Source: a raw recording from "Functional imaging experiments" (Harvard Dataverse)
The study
Two-photon imaging of one mushroom body output neuron type (MBON03, MBON04 or MBON22) in 27 tethered adult Drosophila, each in five 5-min trials. In most flies the trials span the introduction of a second fly; housing also varies.

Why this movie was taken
This female, inferred from its label to be single-housed and never given a second fly, was alone throughout. This is epoch 2 of 5, labelled "before", about 7 min after epoch 1 began; epoch 1 is its control. The head-fixed fly stands on an air-supported ball; walking is not shown and there is no timed stimulus. Neurites of MBON22 (MBON-calyx) express both indicators. Three panels show one field: top, GCaMP6s (green, calcium); middle, GCaMP6s dF/F, black (0 or less) through purple and orange to pale yellow (1 or more), F0 being each pixel's 20th percentile in this movie; bottom, tdTomato (magenta, calcium-insensitive). Single plane, 0.386 µm/pixel, orientation unknown; 300 frames, 1 s apart, each the mean of 8 raw frames. Rigidly aligned and smoothed; edges filled by reflection. Focal drift, deformation and bleaching are uncorrected, so changes shared with tdTomato may not be calcium. The authors excluded the first minute because scanning onset appeared to affect fluorescence.

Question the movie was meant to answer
Does MBON22 calcium vary over 5 min in a fly left alone, and if so where and when?

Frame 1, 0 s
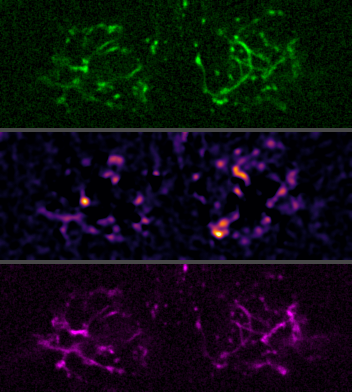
The system is MBON22, a mushroom body output neuron. Known anatomy gives it dendrites in the calyx, posterior pedunculus and ventral lateral horn, one cell per hemisphere, and axon terminals in the crepine of both hemispheres (PMC4273437). Two arbors flank the midline, their centres about 66 µm apart, and many apparent fragments are neurites passing through the plane. Which part of the cell is cut is not stated. The arbors could be calyx dendrites of the left and right cells, but they seem close together for that; they could instead be crepine terminals, where each arbor may hold branches of both cells. In the calyx, projection neurons deliver largely olfactory input to Kenyon cell dendrites, and Kenyon cells also make output synapses there, which can drive MBON22. Depolarisation would let calcium enter its neurites and brighten GCaMP6s, which decays over about a second or more. With no companion or timed stimulus, any variation would reflect ongoing input, internal state or the fly's unseen movement.

At the start, the neurites sit unevenly above their own low baseline. In one arbor, dF/F is highest at the base of the thick curved neurite and along part of its upper arc, while the middle of that neurite is bright in GCaMP6s yet near or below baseline. The other arbor has one small hot spot and weaker elevation along a branch that is also strong in tdTomato. This patchiness could be local calcium, but focal position or scanning onset could also produce it, and one frame cannot separate them.

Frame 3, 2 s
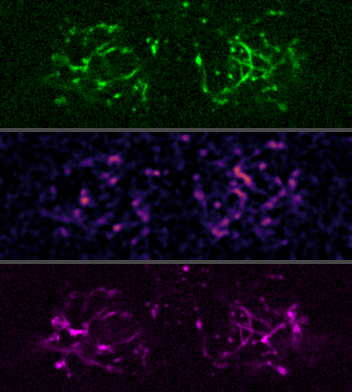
MBON22 shows no clear calcium event here; the tissue mainly seems to shift relative to the imaging plane as scanning begins. Most of the change comes within the first second, and little follows. The strongest dF/F, at the base of the thick curved neurite, falls sharply, while stretches of the same arbor that had been near or below baseline rise toward it.

tdTomato, which does not sense calcium, changes at several of the same places. The long branch in the opposite arbor fades in both indicators, whereas the swelling on the thin neurite next to the midline brightens in both. Neurites slipping out of and into the plane explain these opposite changes better than calcium falling and rising, so much of the initial patchiness was probably positional.

The upper arc of the curved neurite stays moderately above its baseline. That could be lingering calcium, or a plane that differs from the one setting its later baseline.

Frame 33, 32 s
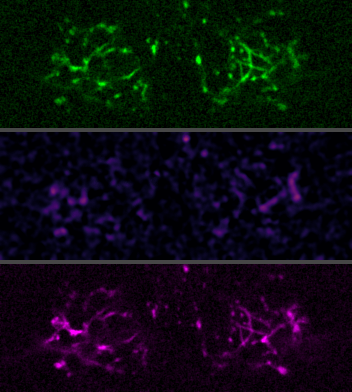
MBON22's clearest change over these 30 s is in its outer branches, farthest from the midline, and it occurs in both arbors. GCaMP6s there rises by roughly a fifth to a quarter between 2 and 15 s and stays raised on both sides until about 30 s, while tdTomato in the same branches changes by only a few percent. Movement explains this poorly, so continuing calcium entry is probable, although scanning onset could contribute within the first minute.

The inner branches do not share this rise. The upper arc of the curved neurite weakens, partly recovers, then falls low between 27 and 32 s, as do that neurite's base and the hot spot in the opposite arbor. This weakens the earlier idea of lingering calcium in the arc, since a clearing load should decline steadily without rebounding. tdTomato also dims along the thin neurite beside the midline and toward the curved neurite's base, so a slow axial drift or tilt of the brain explains much of the inner change.

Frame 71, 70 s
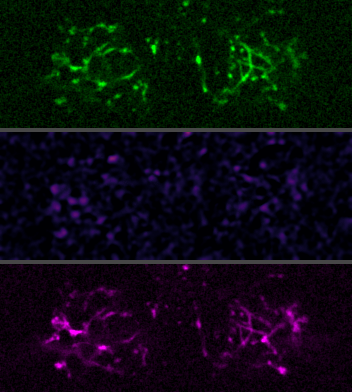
MBON22's outer branches lose their elevation in both arbors together, then partly regain it. GCaMP6s there falls by about a fifth to a quarter between 32 and 46 s, stays low until about 56 s, and recovers by some 10-15% around 57-64 s, holding near that level at 70 s. tdTomato in the same branches mostly stays within about 5%, so calcium probably fell and then partly returned. The fall lies within the excluded first minute, so fading of a scanning-onset effect could also contribute.

The curved neurite does not follow. Its upper arc and base stay weakly raised until about 60 s and subside to near baseline by 70 s. Its base brightens in both indicators near 43-45 s, and the neurite cross-section near the midline dims by about a quarter in both at 45 s before returning a second later. A slight axial movement of the brain therefore explains these inner changes better than calcium does.

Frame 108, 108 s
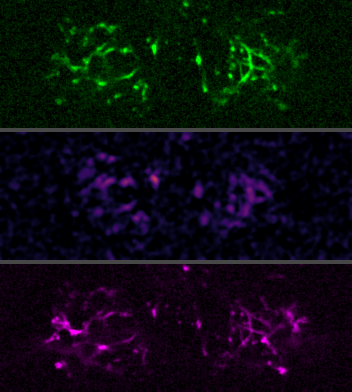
MBON22 shows a plausible calcium rise in the inner branches of both arbors together, and it switches on within about a second. From 70 to 107 s these neurites stay near baseline with only brief, scattered flickers. Between 107 and 108 s GCaMP6s jumps by roughly 15-20% along most of the curved neurite, in the thin neurite beside the midline and across the inner branches of the opposite arbor. dF/F is strongest in the neurite cross-section near the midline.

tdTomato gains about half as much or less in the inner branches, so a small movement contributes but calcium probably explains the rest. The cross-section is the exception: tdTomato there rises by about a quarter, enough to account for its whole gain. Shared input or a common change in state could drive both arbors; the fly's unseen movement could have contributed.

The outermost branches change the other way on both sides. GCaMP6s there drops by about 10-25% in the same second while tdTomato in the main outer branches stays nearly steady. Calcium in inner and outer branches may therefore be controlled separately.

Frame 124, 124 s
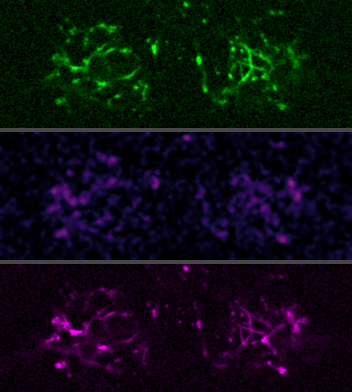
MBON22 keeps part of the rise seen at 108 s in its inner branches while its outer branches swing up and down, in both arbors together. Inner GCaMP6s dips near 116 s but remains about 8-12% above its level before the jump, and recovers by 119-121 s; tdTomato there changes by only a few percent. Calcium in these branches probably stays modestly raised throughout.

The outermost branches change more. From their low at 109 s GCaMP6s climbs by about half by 113 s, sinks again by 121 s, then climbs steeply once more by 124 s. The two sides rise and fall almost in step.

Axial movement that carried these branches through the plane should alter both indicators, yet tdTomato in the main outer branches varies by only about 5%. Repeated calcium entry and clearance over several seconds fits better, perhaps because shared input reaches the outer branches intermittently.

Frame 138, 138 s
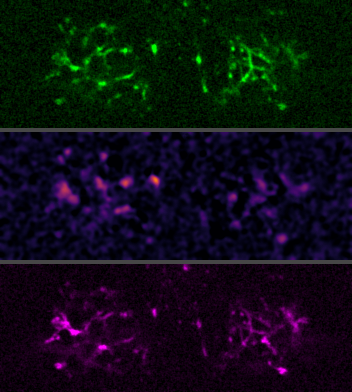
MBON22's outer branches reach their strongest calcium elevation so far, in both arbors together. From 126 to 133 s GCaMP6s stands about 35-50% above its usual level in the outer branches and isolated outer spots on both sides, while tdTomato there stays within about 6%. GCaMP6s clears over about a second or more, so a plateau lasting some 10 s needs continuing calcium entry, perhaps from sustained input shared by the two arbors. By 138 s the main outer branches remain clearly raised on both sides, though already declining.

A different change is superimposed between 133 and 136 s. The neurite cross-section and short inner stretches of the nearby arbor rise, while that arbor's isolated outer spot fades. tdTomato brightens in the cross-section and dims in the spot, and fine neurites along the ring fade in both indicators, so a slight shift or tilt of the brain probably caused this. The opposite arbor's fork dims in both indicators, but its outer spot stays strongly raised. The outer elevation therefore persists through the shift.

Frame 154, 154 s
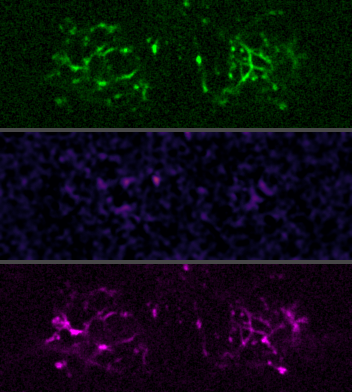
MBON22's outer branches slowly lose their elevation in both arbors. Between 138 and 154 s GCaMP6s in the main outer branches falls unevenly by about a fifth to a quarter on both sides, with a last drop after 152 s, while tdTomato there changes by only a few percent. Calcium has therefore probably fallen. A decline spread over about 16 s is too slow for one load clearing, so the input sustaining the plateau probably waned gradually.

The arbor nearest the neurite cross-section also flickers in its inner branches. They dip by 141 s, recover by 149-151 s and weaken again by 154 s. The changes are small and tdTomato shares them, most clearly in the cross-section, which dims, brightens and dims in step. By 154 s a spot beside it and the fine neurites at the ring's inner edge reappear in both indicators. These inner rebounds are therefore mostly small movements of the brain, not repeated calcium entry.

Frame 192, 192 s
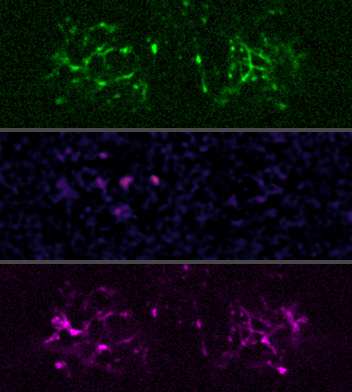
MBON22's calcium is mostly low here, with weak, intermittent rises in the outer branches of both arbors. Between about 159 and 172 s GCaMP6s there comes up several times by roughly 15-25%, falls back by about 178 s and stays low, with a slight return on both sides at 192 s. tdTomato in these branches is much steadier, so brief, weak calcium entry is plausible, perhaps from intermittent calyx input.

The neurite cross-section and short inner stretches near it look more strongly raised, and they flicker between bright and faint until 192 s without a clear decay. tdTomato in the cross-section flickers at least as much, changing by 10-20% from one second to the next, and the fine neurites at the ring's inner edge and the spot beside the cross-section come and go in both indicators. Their repeated brightening is therefore probably the brain returning to a similar position. The inner branches farther from it change little.

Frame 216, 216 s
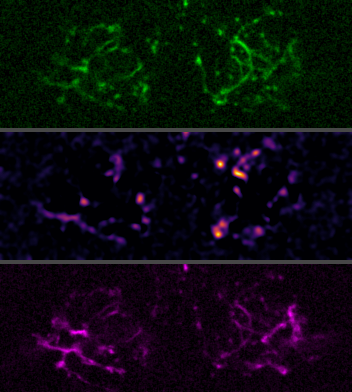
MBON22 shows a modest calcium rise in the inner branches of both arbors, beginning abruptly at 201 s, before the brain shifts. From about 195 to 200 s the inner branches lie low. Within about a second the inner branches near the neurite cross-section and the thin neurite beside the midline then gain roughly 13-15% in GCaMP6s, and the curved neurite's forked middle climbs by a similar amount by 204 s. tdTomato gains much less, so shared input is a better explanation than movement. The outer branches of both arbors fall as this begins, then recover by 207 s, as they did around 108 s. The inner rise lasts to about 212 s.

Between 214 and 216 s both indicators change together. The cross-section and several inner branches largely disappear, a long branch appears in that arbor, and the curved neurite becomes a continuous arc. Calcium cannot redraw tdTomato-labelled anatomy, so a new depth has probably entered the plane, perhaps because the fly moved.

The intense dF/F at the curved neurite's arc and base therefore probably comes largely from neurites replacing darker tissue, though added calcium cannot be excluded. The same arc, base and opposite long branch stood out at 0 s, which strengthens the positional reading of that early pattern.

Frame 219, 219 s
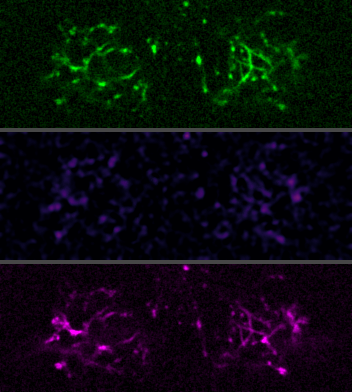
MBON22 shows no true calcium burst here; the brain moves further from its usual position, then returns within about 2 s. The displacement peaks at 217 s, when dF/F is strongest at the curved neurite's arc and base, in that arbor's outer branches and along the opposite arbor's long branch. Meanwhile the curved neurite's forked middle drops below baseline.

tdTomato follows the same course: the long branch is clearest at 217 s, fades at 218 s and is largely lost by 219 s, as the forked middle, the thin neurite beside the midline and the neurite cross-section return. GCaMP6s could decay this fast, so tdTomato's reversal is the stronger evidence for movement. A brief body or proboscis movement probably caused it, though neither is visible.

Back at its familiar depth, MBON22 shows only faint elevation scattered through both arbors, slightly stronger in outer branches. Any calcium added during the excursion was therefore probably small or short-lived.

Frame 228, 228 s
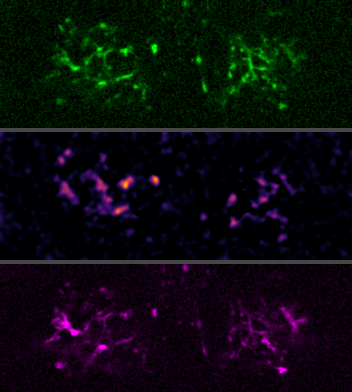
MBON22 rises weakly and then becomes patchy in both arbors as the brain apparently drifts again. Until about 221 s, its neurites stay close to baseline. By 222-225 s the connected branches of the curved neurite's forked middle rise faintly together while tdTomato there barely changes, so a small calcium entry, perhaps from calyx input, is plausible.

From 225 to 228 s the neurite cross-section and inner stretches of its arbor climb steadily to strong dF/F, as the forked middle's elevation breaks into separate patches. tdTomato shows that the plane is changing too: near the cross-section, the spot beside it and the ring's inner-edge fine neurites fade in both indicators, as at 133-136 s, while other branches emerge. In the opposite arbor, the fork loses some strands and an outer branch becomes straighter.

Movement therefore probably explains much of the patchiness. Some inner stretches gain more GCaMP6s than tdTomato, so added calcium remains possible, but this is not a clean transient shared by both arbors.

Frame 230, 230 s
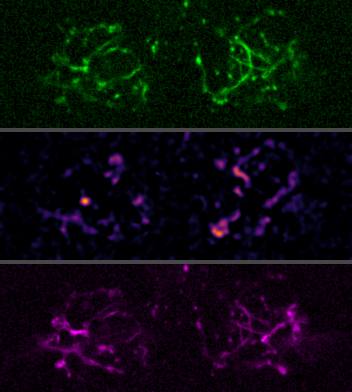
MBON22 shows no convincing calcium event here; the brain apparently swings through its usual position and out to the other side within 2 s. By 229 s the strong dF/F at the neurite cross-section and inner stretches collapses to faint elevation. tdTomato meanwhile restores the familiar branches, including strands of the curved neurite's fork, so the patchiness at 228 s was largely positional.

At 230 s both indicators redraw the anatomy again. The curved neurite becomes a continuous arc joined to its base, a long branch appears in the opposite arbor, and the cross-section breaks into weaker pieces. dF/F peaks at the arc and base while the neurite's middle stays near baseline, and a hot spot sits at the end of a thick opposite branch that tdTomato also shows. This closely matches 0 s and 217 s, so the brain has probably returned to a similar depth. A body movement probably caused the swing. GCaMP6s gains more than tdTomato at the base, so some added calcium there cannot be excluded.

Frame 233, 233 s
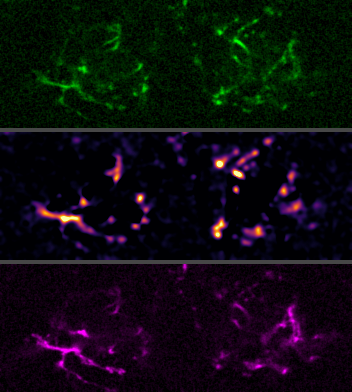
MBON22 shows no demonstrable calcium transient here; the brain apparently creeps further from its usual position, then jumps. From 230 to 232 s the anatomy shifts only gradually while dF/F climbs at the curved neurite's upper arc and base. Within the next second, both indicators lose the neurite's continuous middle and the thin neurite beside the midline, and the opposite arbor's ring breaks up. A long, branched neurite there sharpens strongly in both.

The very high dF/F along that branch is therefore largely new tissue measured against a baseline taken mostly at another depth. The arc and base also reach strong dF/F, but this does not require calcium entry. GCaMP6s at the base gains only about 10% over the slow climb, roughly half of it shared by tdTomato, and it dims at the jump. A small added calcium signal cannot be excluded.

The lost middle and clear long branch match 217 s better than 230 s did, so 230 s was probably an intermediate position. The fly's unseen body movement is a likely cause.

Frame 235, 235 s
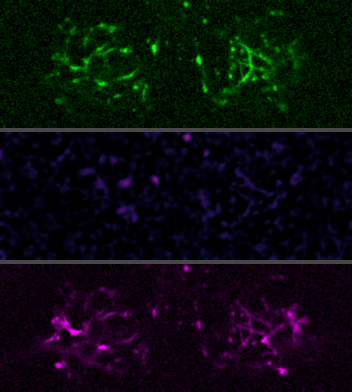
MBON22 comes back to its usual depth with almost no calcium elevation, so the high dF/F at 233 s was mainly the brain's displacement. At 234 s both indicators show the two anatomies together: the opposite arbor's long branched neurite persists, weaker, while the curved neurite's forked middle and the thin neurite beside the midline reappear. Since each frame averages one second, the brain probably moved back within that second rather than passing through a real intermediate depth. By 235 s the long branch is gone, and the fork, ring and neurite cross-section are restored in tdTomato too.

GCaMP6s clears over about a second or more, so a strong rise throughout the cell should have left some signal in these returning branches. Only faint elevation lines the fork, with small spots at the cross-section and a nearby inner branch. This makes a large shared calcium rise during the excursion unlikely, although local calcium in the branches now out of plane cannot be tested.

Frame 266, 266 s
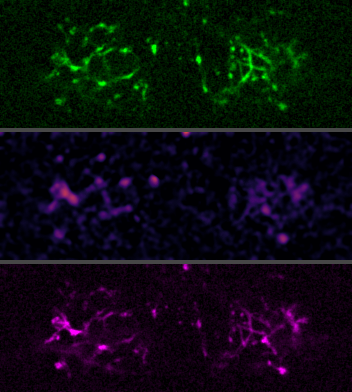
MBON22 shows a brief calcium rise in the outer branches of both arbors, peaking at 265-266 s. From 240 to 261 s only the curved neurite's forked middle is raised, by about 5-10% relative to tdTomato, which keeps the same anatomy; weak ongoing calyx input could sustain this. Outer GCaMP6s then climbs by about 45-60% within 4 s on both sides, most visibly in the thick branch of the arbor nearest the neurite cross-section and in the isolated outer spots. Several inner branches of that arbor rise slightly too, while the fork eases.

tdTomato in these outer branches is steady within about 5%, so movement explains the gain poorly, unlike at 217 and 233 s. The same branches rose together to a similar height at 126-133 s, so this looks like a second, sharper instance of that shared drive. Shared input or a change in state could cause it. The thin neurite beside the midline stays near its usual level, so calcium entry is uneven across the arbor. Whether the rise lasts is not yet visible.

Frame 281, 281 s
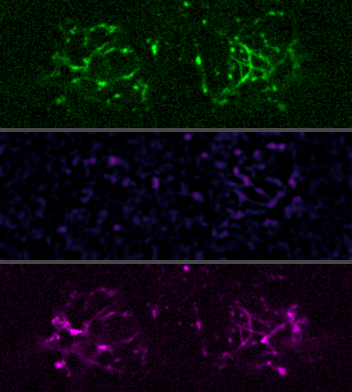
MBON22's rise at 266 s is short-lived. Outer GCaMP6s loses about half of it by 268-269 s and most of the rest by 271-272 s, on both sides. tdTomato in the same branches stays nearly steady, so movement does not explain the fall. A decline over about 5 s is somewhat slower than GCaMP6s clearance alone, so calcium entry probably tapered off rather than stopping at once, in response to shared input or a change in state.

The cross-section and a nearby inner branch rise again by 276 s without the outer branches, then weaken. Local input or slight movement could explain this.

By 281 s that arbor is near baseline, while the opposite one carries faint, thin elevation along its fork and outward branch. tdTomato makes that branch more continuous and reshapes the outer tips, so a small brain shift probably contributes there.

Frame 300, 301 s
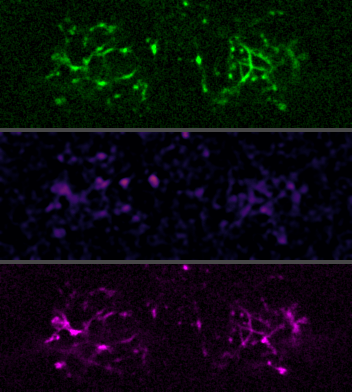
MBON22 ends the trial with two more rises shared by the outer branches of both arbors. From 285 to 286 s GCaMP6s there climbs by roughly 15-35%, stays raised until about 290 s, and falls back by 292-294 s. It rises again from about 296 s and is still raised at 301 s. tdTomato in these branches stays within about 5%, so calcium entry is likely, as at 266 s, perhaps from intermittent shared input.

The neurite cross-section and inner stretches near it do not follow this timing closely. They are raised at 285 s, weaken by 288 s while the outer branches stay up, and rise again between 295 and 298 s. tdTomato in the cross-section changes too, and the opposite arbor's outward branch becomes less continuous in both indicators, so slight movement persists there. The fork is low at 298 s and mildly raised at 301 s.

Over this trial the lone fly's MBON22 probably varies most in its outer branches, in both arbors together. The strongest episode was the plateau at 126-133 s and its slow decline, with briefer rises at 266, 286-290 and 296-301 s. The largest dF/F changes were mostly brain movement.

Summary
MBON22 collects calyx input, largely from projection neurons and Kenyon cells, and sends axon terminals to the crepine on both sides (PMC4273437). The two arbors may be dendrites of the left and right cells or bilateral terminals; the plane does not settle this. Depolarisation would let calcium in and brighten GCaMP6s, while tdTomato follows anatomy.

The clearest variation is in the outer branches, which rise and fall together in both arbors while tdTomato stays nearly steady. They were raised from about 8 to 32 s, within the excluded first minute. They swung at 109-124 s, held a plateau 35-50% above their usual level at 126-133 s, then declined until about 155 s. Briefer rises came at 265-266, 286-290 and 296-301 s. The inner branches of both arbors stepped up modestly, by about 15-20%, at 108 and 201 s, as the outer ones briefly dropped.

The largest dF/F values came at 0, 216-217 and 230-233 s, when tdTomato also changed anatomy: the brain had probably moved. Repeated brightening of the neurite cross-section near the midline also largely follows tdTomato.

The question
Yes, probably. MBON22 calcium varies over seconds to tens of seconds in this fly left alone, mainly in the outer branches and in both arbors together. The best evidence is the plateau at 126-133 s with its slow decline, and the brief rise at 265-266 s. After the first minute and outside the large movements, the main outer branches' GCaMP6s relative to tdTomato is strongly correlated between arbors (r about 0.96), although their tdTomato tends to change in opposite directions, which argues against tilt. The same branches also vary together in this fly's epochs just before and just after. The inner steps at 108 and 201 s are smaller and less certain. No transient fills both arbors evenly.

The strongest dF/F, at 0, 216-217 and 230-233 s, does not show calcium variation by itself, because tdTomato changes too. A single plane cannot follow branches that leave it, and without a walking record or stimulus, the cause of the calcium changes remains unknown.

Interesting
1. The brain reached a similar displaced position at 0, 216-217 and 230-233 s, sometimes within a second or two. The start is probably settling after scanning began, since the epochs before and after also start displaced. A stereotyped action, such as proboscis extension, could cause the later ones. Recurrence is fairly certain; its cause is a guess. Video of the body and proboscis, with tdTomato volumes, would test it.

2. Outer branches vary separately from inner ones, sometimes in opposite directions (108-109 and 201-204 s), yet in step across the midline. This could mean compartments with different inputs or regulation. If the arbors are bilateral terminals, branches of one cell on both sides could explain the symmetry. Confidence in the pattern is good, in its cause low. Tracing single cells, fast volumetric imaging, then silencing projection neurons or Kenyon cells, would test it.

3. The curved neurite's fork and the swelling beside the midline have three to four times more GCaMP6s relative to tdTomato than the outer branches. Resting calcium or indicator distribution could differ between compartments, or the outer branches could belong to a different labelled neuron. The contrast is clear, its meaning uncertain. Comparing GCaMP6s with a calcium-insensitive GFP, or saturating it with ionomycin and calcium, would help.

